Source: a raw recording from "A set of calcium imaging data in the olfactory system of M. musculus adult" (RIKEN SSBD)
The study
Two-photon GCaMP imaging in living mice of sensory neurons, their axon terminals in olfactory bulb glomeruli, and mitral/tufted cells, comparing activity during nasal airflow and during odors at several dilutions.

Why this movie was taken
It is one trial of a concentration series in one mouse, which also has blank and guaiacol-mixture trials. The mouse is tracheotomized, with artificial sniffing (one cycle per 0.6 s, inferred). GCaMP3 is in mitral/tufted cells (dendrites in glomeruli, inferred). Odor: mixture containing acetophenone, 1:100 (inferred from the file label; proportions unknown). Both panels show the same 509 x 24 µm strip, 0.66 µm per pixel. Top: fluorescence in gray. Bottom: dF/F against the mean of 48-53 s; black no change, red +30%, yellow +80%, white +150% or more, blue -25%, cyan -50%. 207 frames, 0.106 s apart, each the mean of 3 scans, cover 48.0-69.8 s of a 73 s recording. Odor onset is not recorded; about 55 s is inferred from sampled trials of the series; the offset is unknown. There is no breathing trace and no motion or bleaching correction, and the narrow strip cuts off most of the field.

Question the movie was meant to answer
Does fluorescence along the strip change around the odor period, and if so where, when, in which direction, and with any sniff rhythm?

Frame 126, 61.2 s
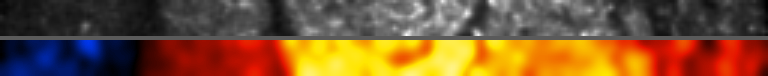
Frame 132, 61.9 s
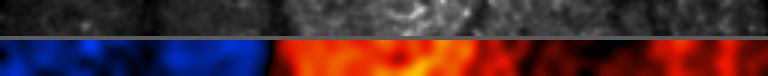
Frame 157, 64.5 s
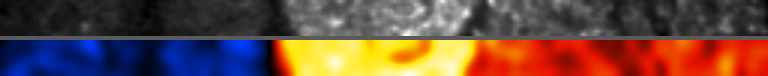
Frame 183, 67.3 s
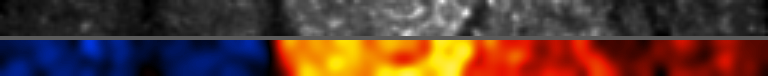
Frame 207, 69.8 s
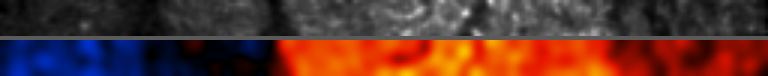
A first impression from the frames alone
Both flanking glomeruli bottom out when the middle one restarts and climb as it declines. Frames: as the middle glomerulus jumps between 61.9 and 62.9 s, the tufts to its left sink to their deepest low and much of the glomerulus to its right falls to or slightly below baseline. As the middle one weakens to 69.8 s, the left flank returns to about baseline and the right flank rises to a similar level to the middle. The far-right tufts do not follow this pattern and slowly decline. Established: periglomerular and short-axon cells can inhibit neighboring glomeruli. Inference: a slow surround set by the total activity of the middle glomerulus could produce this inverse relation on a scale of seconds, even though sniff phases argue against cycle-by-cycle inhibition. A shared cause, such as odor clearance with different receptor affinities and adaptation, could imitate it.

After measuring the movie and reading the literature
Neighbors' lows precede middle glomerulus restart; surround unproven
In one recording from a mouse's smell center, two glomeruli beside one that re-activated after a strong odor were low and slowly came back, but both had already fallen before it restarted and one recovered while it was still at its peak, so the pattern does not show that the middle one inhibited its neighbors.

Mitral/tufted dendrites in five regions were followed through one strong (1:100) odor trial in one mouse. The first reader saw both neighbors of the middle glomerulus bottom out as it restarted and climb as it declined, and suggested a slow inhibitory surround.

What cannot be tested comes first: no movie opened shows sensory input, odor concentration or silencing of the middle glomerulus, so cause is inferred. The restart occurs in 1 of 5 movies.

The levels are real. The immediate left glomerulus reached -20% and returned to about -5%; the right one reached zero and rose to about +40%; the middle jumped from +40% to +124%, then declined to about +46%; the far right drifted from 32% to 20%. Shift was about 0.25 pixel at most, and the blank lacks the pattern.

The order does not fit a surround. Both flanks fell together with the middle and were at their floor before it restarted, which added no drop. The right flank then rose from 5 to 28% while the middle stayed at 109 to 102%. The far-left tufts never returned to baseline. Correlations of -0.97 and -0.84 come from near-monotonic traces; detrended values depend on the method and support neither side.

In 2 of 3 weak-odor trials the right glomerulus shows a trough and rise although the middle never restarts, and in 3 of 3 the far-left tufts go low. That meets the first reader's refutation criterion for these regions.

The left neighbor is less clear. In 3 of 3 weak-odor trials it is suppressed by 10-16% and nearly loses its sniff rhythm while the middle is driven; after the restart it is again suppressed and arrhythmic, recovering as the middle declines. Selective inhibition would do this, and so would odor silencing its airflow-driven input. Against control by the middle: at the same middle level (+100 to +116%) it was at +50% during odor and -16 to -20% afterward, and at weak-odor offset it was back at baseline with the middle still at +77 to +93%, though slow indicator decay weakens that point. The blank's offset dip of 7% may contribute.

In print, dose-dependent excitation and suppression of M/T glomeruli are known (PMC11908152), and M/T suppression usually accompanies reduced glutamate input (PMC8059884). The probable source paper could not be read.

Conclusion: levels confirmed, coupling to the restart not. Glomerulus-specific clearance and adaptation is most likely (about 70%); a selective left-side link remains possible (about 15%). Glutamate imaging in the left glomerulus with an odor trace would decide.

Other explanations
1. M-driven slow surround on both flanks (about 5%). For: opposite trends after 63 s. Against: lows precede the restart (2 of 2 flanks), R1 rises at M's plateau, R1's trough appears without restart in 2 of 3 weak-odor trials.

2. Selective inhibition of L1 alone, by M or a co-tuned glomerulus (about 15%). For: L1 is suppressed and loses its rhythm while M is driven in 3 of 3 weak-odor trials (sniff-band SD 1.4-1.9 against 3.9-4.4 at baseline); after the restart SD is 0.6, recovering to about 4 as M declines. Against: L1 at +49 to +50% with M at +100 to +116% during the strong odor (direct excitation could override inhibition); fall precedes the restart; L1 back to baseline at weak-odor offset with M at +77 to +93%; detrended coupling no stronger than for FR; in 1 of 3 weak-odor trials (Gua 1:8100) L1 reached -12% with M at +3%, a marginal one-frame lead.

3. Receptor-level suppression of L1's airflow-driven input by odor. Part of the best explanation; predicts the same L1 behavior as rival 2. Needs terminal or glutamate imaging.

4. Valve or airflow change at offset (about 7%, as a main cause). The blank shows L1 +9% at 56-57.2 s and -7% at 62.4-63 s, so up to a third of L1's -20% could be of this kind; it cannot explain M's restart or R1's rise.

5. Artefact: bleaching, drift, focus, scaling or averaging (below 3%). Opposite changes across borders, little drift, at most 1.8% of M gray pixels saturated.

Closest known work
Nearest: PMC11908152 (opened). M/T glomeruli in awake mice show excitation, suppression and non-monotonic concentration responses, attributed to intra- and interglomerular inhibition. Same: suppressed M/T glomeruli and one whose sign changes with concentration. Left as new: only a single-trial sequence in which a glomerulus restarts after a strong odor while a neighbor stays suppressed; the passages read do not cover it.

PMC8059884 (opened): suppressed M/T calcium was nearly always accompanied by suppressed glutamate input. Same: suppressed M/T responses. Differs: images input; favors an input-side origin.

PMC6367436 (opened): strong lateral inhibition from about 5% of unorganized surrounding glomeruli, not distance dependent within 1 mm. Same: interglomerular inhibition. Differs: optogenetics and spikes; against a simple nearest-neighbor surround, allows a selective link.

PMC7335155 (opened): antagonism and inhibitory responses in sensory neurons. Same: odor-driven suppression. Differs: sensory neurons and mixtures.

PMC13116878 (opened): basal, airflow-driven glomerular activity that permits graded decreases. Same: a baseline that can be suppressed. Differs: no odor-offset sequence in passages read.

PMC3610170 (opened): offset responses in awake mice can come from sniff bursts. Differs: here the rhythm is regular.

PMC4672005 (opened): concentration and adaptation in M/T cells; the passages found did not treat offset.

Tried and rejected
- Two-sided surround: rejected on timing (2 of 2 flanks) and because R1's trough occurs without restart in 2 of 3 weak-odor trials.
- Raw correlations as evidence: rejected; monotonic trends, and FR gives +0.91.
- Detrended correlation of R1 (+0.78) as evidence against the surround: withdrawn; it vanishes with third-order detrending.
- L1 as a fixed function of M: rejected by matched M levels within the movie.
- L1's lead over M at onset: one frame, near the baseline trough, not decisive.
- L2 recovery: 2-3 percentage points, not counted as a climb.
- Processing artefacts: each frame averages 3 scans (0.106 s) and dF/F is blurred over 4 µm, both too small to make second-long changes across whole glomeruli. My six-frame smoothing could blur timing by about 0.3 s, so order was taken from unsmoothed frames and separate sniff means. A low 48-53 s baseline or detector offset could scale percentages but not their order. The 24 µm strip hides other glomeruli, which could be the real driver.

